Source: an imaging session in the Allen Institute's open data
# Some interneurons near the surface of visual cortex fade as a film repeats and rebound when it changes

A mouse watched the same 81-second film twenty times, and then the screen moved on to something else. Average activity among the inhibitory neurons of its primary visual cortex changed by only about 1%. Beneath that steady average, two small groups traded places. One, concentrated in layer 1 and at its lower border, had been fading for 27 minutes and sprang back within about a second. The other, spread across all the recorded depths, dropped. In this animal, new footage changed which interneurons were active far more than it changed their total activity.

## The circuit and the experiment

Cortical inhibition comes from several families of interneurons. Parvalbumin (PV) cells pool local excitation and inhibit cell bodies. Somatostatin (SST) cells inhibit dendrites, and many send axons up to layer 1. VIP cells mainly inhibit other interneurons, especially SST cells. Layer 1 has interneurons of its own, many marked by the gene NDNF. They sit among the tips of pyramidal dendrites, where input from distant brain areas arrives.

This five-month-old male carried the calcium indicator jGCaMP8s in inhibitory neurons of all families. The recording does not reveal which cell belongs to which, so every family name attached to a result below is a guess. It followed 479 cells in a column 400 µm wide, at eight depths from 36 to 330 µm. Percentage changes in activity refer to fluorescence, an indirect measure of firing.

The session involved no task. The mouse saw 28 clips once each over 26 minutes, then the repeated film for 27 minutes, then 27 further clips once each. "New" here means not shown earlier that day. The footage itself was unavailable, so responses can be tied to moments but not to what was on the screen. Those moments are placed two seconds later than logged, to match the cells' responses to clip changes. The mouse was a keen runner. It ran for 65% of the 76 minutes, typically at 43 cm/s, and covered about 1.2 km on its disc.

## New footage shifts activity from one group to another

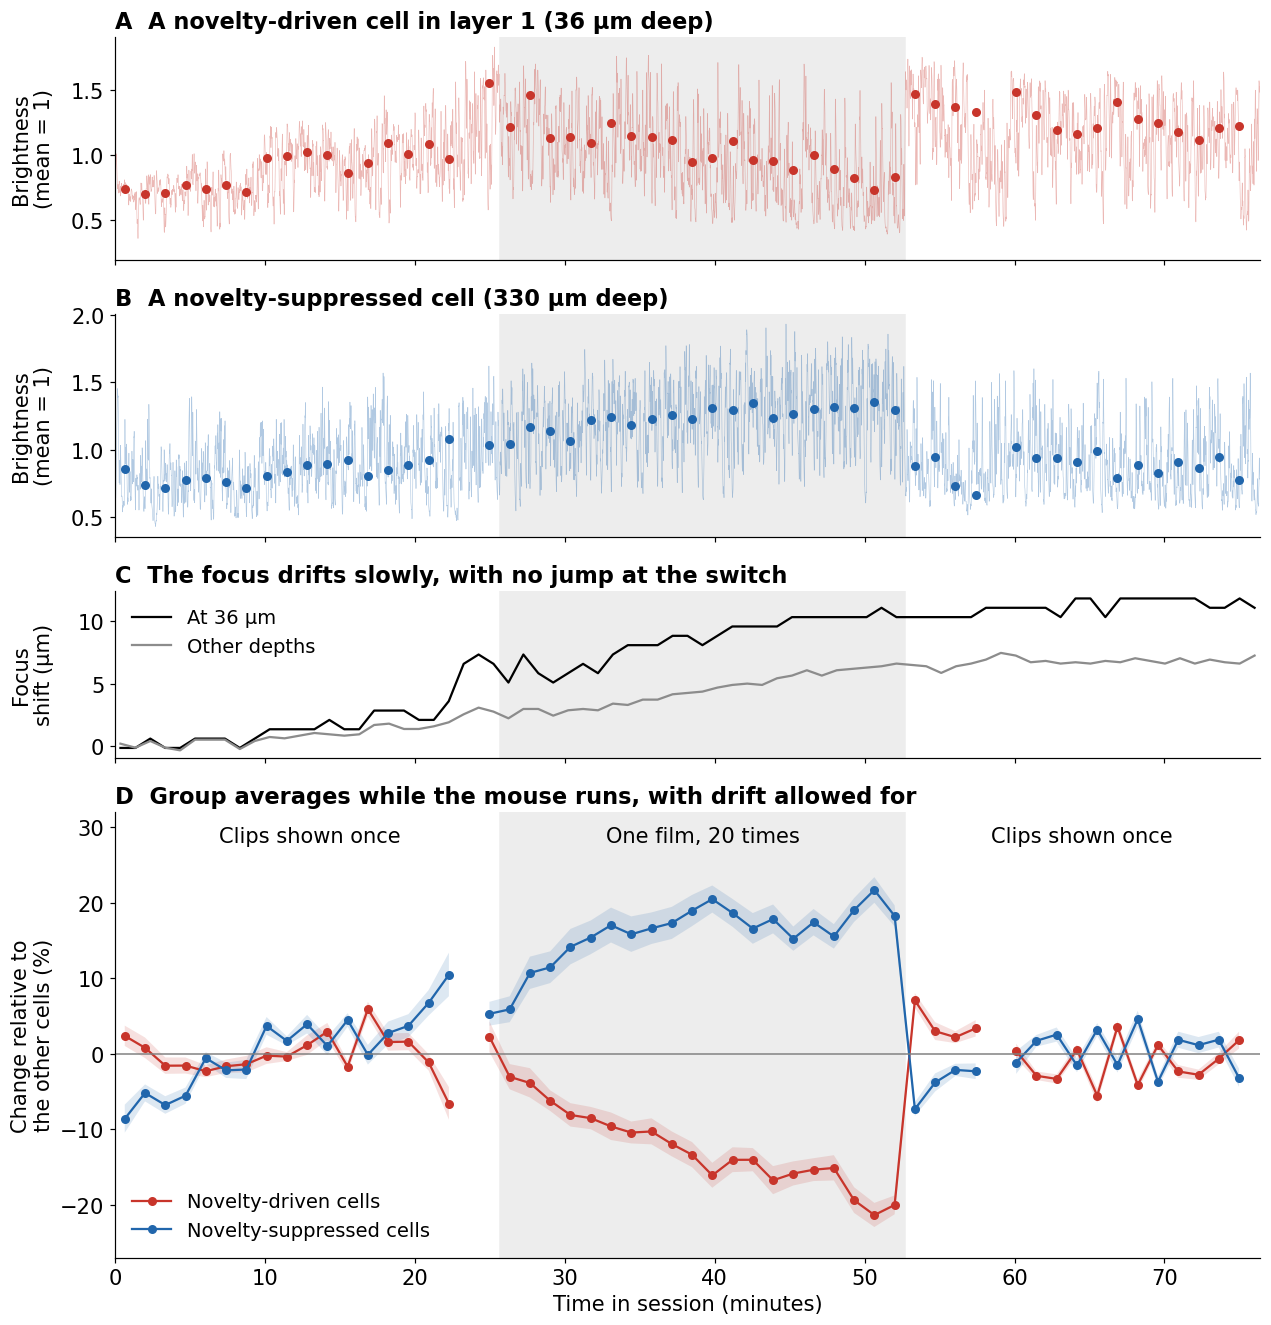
Each dot in the figure is an 81-second average taken while the mouse ran, and the gaps are long rests. When new clips returned, 45 cells (9%) became at least 15% more active over the next five minutes than over the previous five, relative to the typical cell. Their median rise was 23%. I call them novelty-driven. Another 38 cells (8%) fell by a matching margin, with a median drop of 18%. I call them novelty-suppressed. The groups are the two ends of a continuous range. On stretches not used to pick the cells, the rise was about 20% and the drop about 13%.

Once a slow drift of focus was allowed for, no other moment divided the population so strongly. At 35 comparison times, the typical count was one cell rising and two falling. The nearest rival came nine minutes into the session, when 34 cells rose, but only eight of those belonged to the novelty-driven group.

The novelty-driven cells did not simply respond poorly to this particular film. On its first viewing they were only 3% below their usual level, measured against the other cells (panel D). They were 10% below on viewings five to eight and 19% below on the last four. New clips briefly lifted them to 7% above, and they stayed recovered for the rest of the session. The loss built up over many minutes and vanished with a change of footage, which points to habituation specific to the stimulus. General fatigue would not have reversed so quickly.

The novelty-suppressed cells ran the opposite course. They were 6% above their usual level on the first viewing, 16% above by viewings five to eight and 19% above on the last four. Their drop at the switch is clear, but their climb is less certain. They were already creeping upward before the repeats began, and extending that trend removes the climb.

The focus drifted by 6 to 12 µm during the session, brightening some cells and dimming others. Drift was greatest at 36 µm, where it exceeded the Allen Institute's quality limit of 10 µm. The focus moved less than 0.5 µm across the switch, so the step is secure, but the slow fade is less so. In plain brightness only 26 of the 45 cells dimmed during the repeats, and panel A shows an especially clear case. Panel D separates fade from drift by assuming that cells were equally active in the two runs of clips, and the fade was just as large when drift was predicted from the first run alone. A measure insensitive to overall brightness also supports it: as viewings accumulated, 36 of the 45 cells sank toward the bottom of their own activity range, against half of the other cells.

Running does not explain the step. Running speed averaged 42 cm/s before the switch and 43 cm/s after it. The step also appeared, more weakly, while the mouse stood still: up 11% in one group and down 14% in the other. A cell's sensitivity to running or to focus drift did not predict its step, and the tissue surrounding these cells changed by 1% or less. Alertness that waned during the repeats and revived with new footage remains a possible cause, because no pupil measurement was available.

## The novelty signal is strongest near the surface

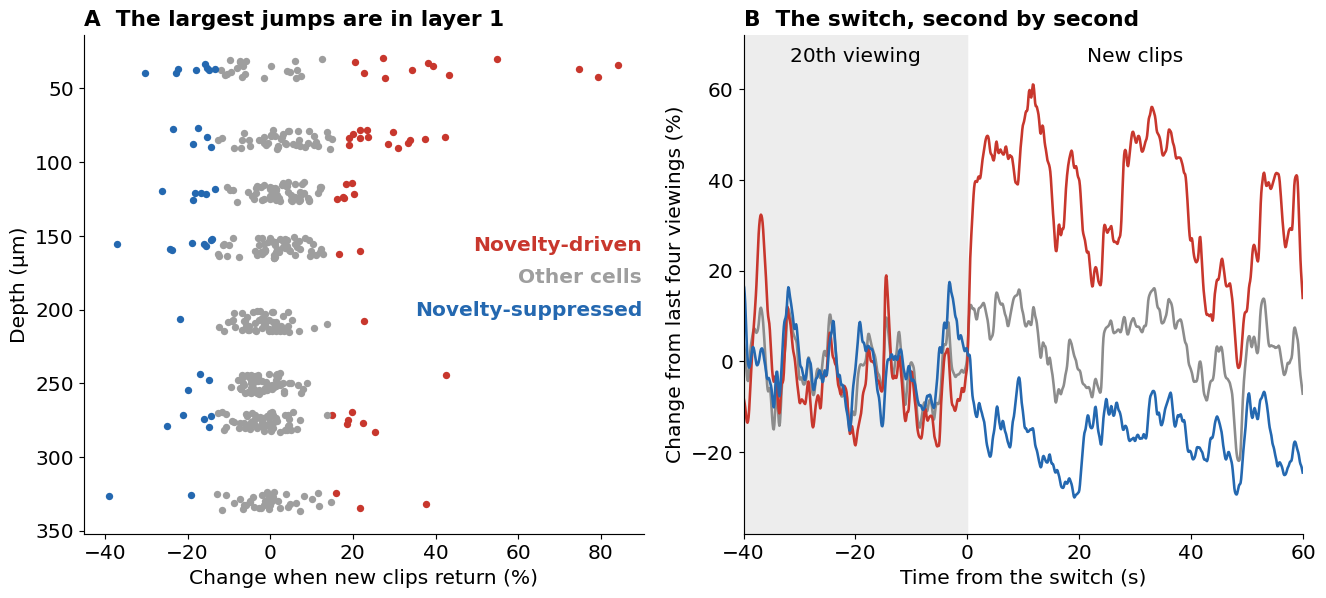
Novelty-driven cells made up 25% of the interneurons in the top 100 µm (26 of 103) and only 5% of those deeper (19 of 376). The three most extreme cells all lay at 36 µm, well inside layer 1, and rose by 75%, 79% and 84%. The group's response was fast. It was about 20% up within 0.4 seconds of the switch and 35% up at one second, while cells outside the two groups rose by about 12%. During that second the mouse slowed sharply, which ordinarily lowers interneuron activity.

Layer 1 was divided, however. Of the 41 cells at 36 µm, 12 were novelty-driven and eight were novelty-suppressed. Suppressed cells occurred at every depth, and the two strongest, which fell by 37% and 39%, lay at 158 and 330 µm. Neither group formed a patch across the cortical surface.

Other work suggests who these cells might be. In auditory cortex, NDNF cells in layer 1 respond less to sounds that have been repeated without predicting anything (Abs et al., 2018). In visual cortex, VIP cells are driven by novel images and suppressed by familiar ones (Garrett et al., 2020). SST cells in layer 4 become more active as a stimulus grows familiar over days (Hayden et al., 2021). My guess is that the novelty-driven cells are NDNF cells joined by some superficial VIP cells, and that the deeper suppressed cells are SST cells. Those studies concerned experience across days. This session suggests that a similar rebalancing can develop within half an hour of passive viewing.

## The two groups were already opponents before the repeats began

The groups were defined by one event, 53 minutes into the session. Yet the novelty-driven cells already behaved as a team during the first 26 minutes. Pairs of them had an average correlation of 0.31, against 0.17 for random cells at the same depths. Pairs of novelty-suppressed cells were no more alike than random ones, so that group may be a mixture. When the very first clip came on, the novelty-driven cells rose by a median of 87%. Cells outside the two groups rose by 16%, and the novelty-suppressed cells fell by 5 to 15%, sinking further as the clip went on.

The opposition also ran from second to second. Two random groups of this size rise and fall almost as one, with a correlation of 0.87, because most interneurons share the same visual and movement signals. These two groups had a correlation of only 0.10. With the shared signal set aside, it was −0.61, more negative than in any of 1,000 random groupings. Accounting for running left that figure unchanged.

Mutual inhibition would produce such a seesaw. SST cells are known to restrain the sensory responses of NDNF cells (Abs et al., 2018), and SST and VIP cells inhibit each other. Repetition might therefore tilt a competition that is always under way, strengthening one side until it holds the other down. Opposite inputs from elsewhere could give the same correlations, and this recording cannot show a synapse.

## Most interneurons share a response to the film, and a few invert it

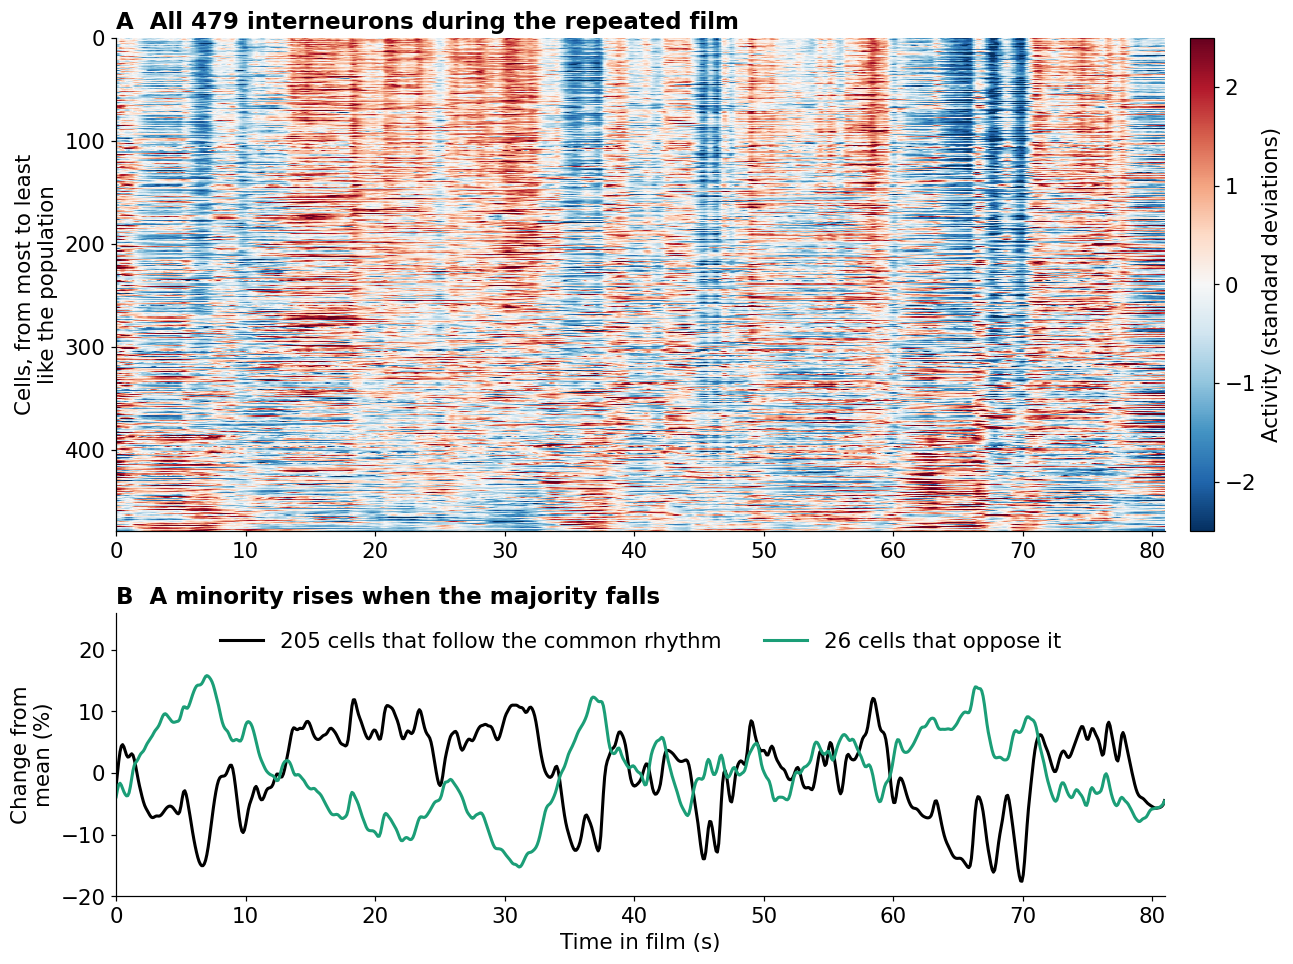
Despite all the running, vision was the stronger influence during the repeats. Every one of the 479 cells followed the film more reliably than chance. On viewings held aside for testing, the film predicted 34% of the typical cell's variance, running predicted 13%, and the two together about 55%. The most faithful cell, at 208 µm, reached 81% from the film alone. The population identified which of the 81 seconds was on screen 96% of the time, where guessing would give about 1%.

The vertical stripes in the figure show how much of this response is shared. Two thirds of the cells tracked the population's time course with a correlation above 0.3, and 205 close followers (43%) exceeded 0.5. That is the expected behaviour of cells that pool many excitatory neighbours, as PV cells do. These followers barely moved, as a group, when new clips returned. If many are PV cells, half an hour of repetition did not produce the disengagement that PV cells show after days of familiarity (Hayden et al., 2021).

Twenty-six cells (5%) inverted the common pattern in both odd and even viewings, most of them weakly, with a typical correlation of −0.2. Together they were low during scenes that drove the majority and high during several of the lulls. The opposition was specifically visual. On viewings not used to pick the cells, their average film response had a correlation of about −0.45 with that of the followers. The two groups' fluctuations from one viewing to the next instead had a correlation of +0.57. Running raised the inverted cells too, though only by 4%, against 9% for other cells. The count is approximate, since only ten cells qualified when background light was left in the signals.

Only three of these cells were novelty-driven, so opposing the film and signalling novelty were largely separate jobs. Strong visual stimuli are known to suppress many VIP cells (Millman et al., 2020), and visual stimuli uniformly suppress the rarer Sncg family (Bugeon et al., 2022). The inverted cells may belong to these families, inhibited by their neighbours during strong scenes and released during weak ones, although VIP cells usually respond strongly to running.

## Cells at middle depths agree most about the film

The layers differed in how much their cells agreed. At 208 µm, in the middle of layer 2/3, the average correlation between cells' film responses was 0.34. It fell to about 0.14 at the two deepest levels. At 36 µm, in layer 1, it was 0.08, although individual cells there followed the film just as reliably as the population at large.

Depth therefore separated cells more than sideways distance did. Cells at neighbouring depths and within 100 µm of each other sideways had film responses that correlated at 0.18 on average. More than 300 µm of sideways separation lowered this only to 0.15. A vertical separation of 150 µm or more lowered it to about 0.10, even for cells lying nearly above one another. Per micrometre, similarity fell about four times faster with depth than across the surface. Most of that contrast arose because cells at middle depths followed the shared response most closely. With the shared response set aside, similarity fell only about 1.4 times faster with depth. The contrast was also much smaller among the cells whose focus was steadiest.

A field this small views largely overlapping parts of the screen, so sideways position probably changes a cell's input only modestly. Depth changes both the mixture of cell families and their sources of excitation. Mid-layer cells may draw on a common local pool, while layer 1 cells sample more varied inputs from afar.

## Running recruits interneurons more strongly after a rest

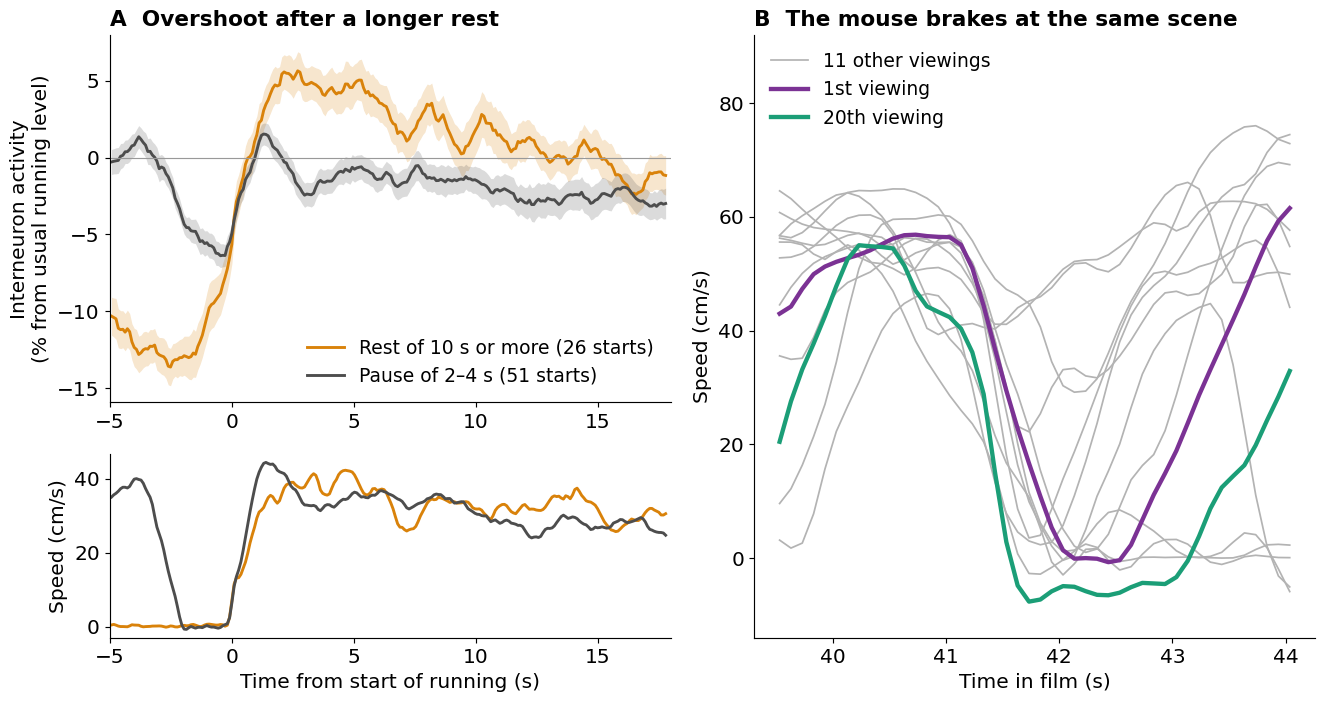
Running raised activity in 78% of the cells, and the median change across all cells was 9%. This agrees with the broad recruitment of interneurons by locomotion during visual stimulation (Pakan et al., 2016). At least half of the rise from standing to sprinting was already present at a slow walk. Running also appeared to shift the tissue slightly in depth, which exaggerated the effect in some cells. Among the cells with the steadiest focus, the median rise was 7%.

Less expected was a dependence on the recent past, shown in the left panels. After a pause of two to four seconds, the population simply returned to its usual running level. After a rest of ten seconds or more, it overshot that level by 4.5% during the first few seconds, and the excess took about 15 seconds to subside. Speed was nearly the same in both cases, about 37 cm/s. During the repeated film, where the response to the scene could be subtracted, the overshoot was nearer 3% and less certain. The two longest rests, of two and just over three minutes, were followed by overshoots of 14% and 11%. After longer rests, activity began climbing about a second before the run did, often along with small fidgets on the disc.

Interneurons therefore appear to register the change of state as well as the movement. Noradrenergic axons in cortex are active during brief surges of arousal, while cholinergic axons stay active through locomotion (Reimer et al., 2016). The overshoot could reflect the first signal and the plateau the second, though neither was measured here.

Running suppressed only 18 cells (4%) once the tissue shift was allowed for, and fewer still with background light left in. Five of them lay in layer 1, including the strongest, which fell by about 20%. Some subtypes of neurogliaform cell, a common layer 1 interneuron, are known to prefer quiet states (Bugeon et al., 2022), and these cells may be among them.

## One scene stops the mouse, even on the twentieth viewing

Running speed was mostly unrelated to the film, but one moment stood out, shown in the right panel above. The mouse was running at the 41-second mark on 13 viewings, and on 11 of them it lost more than half its speed within about a second and a half. Across the film as a whole, that happened 30% of the time. Median speed fell from 55 to 1 cm/s. Ten of the 11 slowdowns passed half speed between 41.3 and 41.7 seconds. None of 5,000 random realignments of the viewings produced so sharp a drop anywhere in the film. The mouse also slowed as the film ended, on 12 of the 15 viewings in which it was running, though less sharply.

The reaction at 41 seconds showed no sign of wearing off. It was present on the first viewing and the twentieth, and was equally deep in the first and second halves of the series. Sudden light is known to halt running mice through a pathway involving the superior colliculus (Visser et al., 2024), and an abrupt event in this scene may have triggered a similar reflex. Whatever faded in the superficial interneurons, the animal had not stopped reacting to the screen.

## What this suggests about the circuit

In this one mouse, interneurons did at least two separable things. A large pool tracked the current scene and the animal's movement, with little regard for whether the footage had been seen before. Two smaller, opposed groups shifted their balance between repeated and new footage, and the novelty-driven side sat mainly near the dendritic tips of pyramidal cells. My guess is that this balance regulates how strongly long-range input affects those dendrites when the world is new or predictable.

The evidence rests on one repeated film and one return to new footage, so differences in their content may contribute. Molecular identification of the same cells would test the proposed families. Showing the old film again after the new clips would test whether the circuit had stored a memory of it.

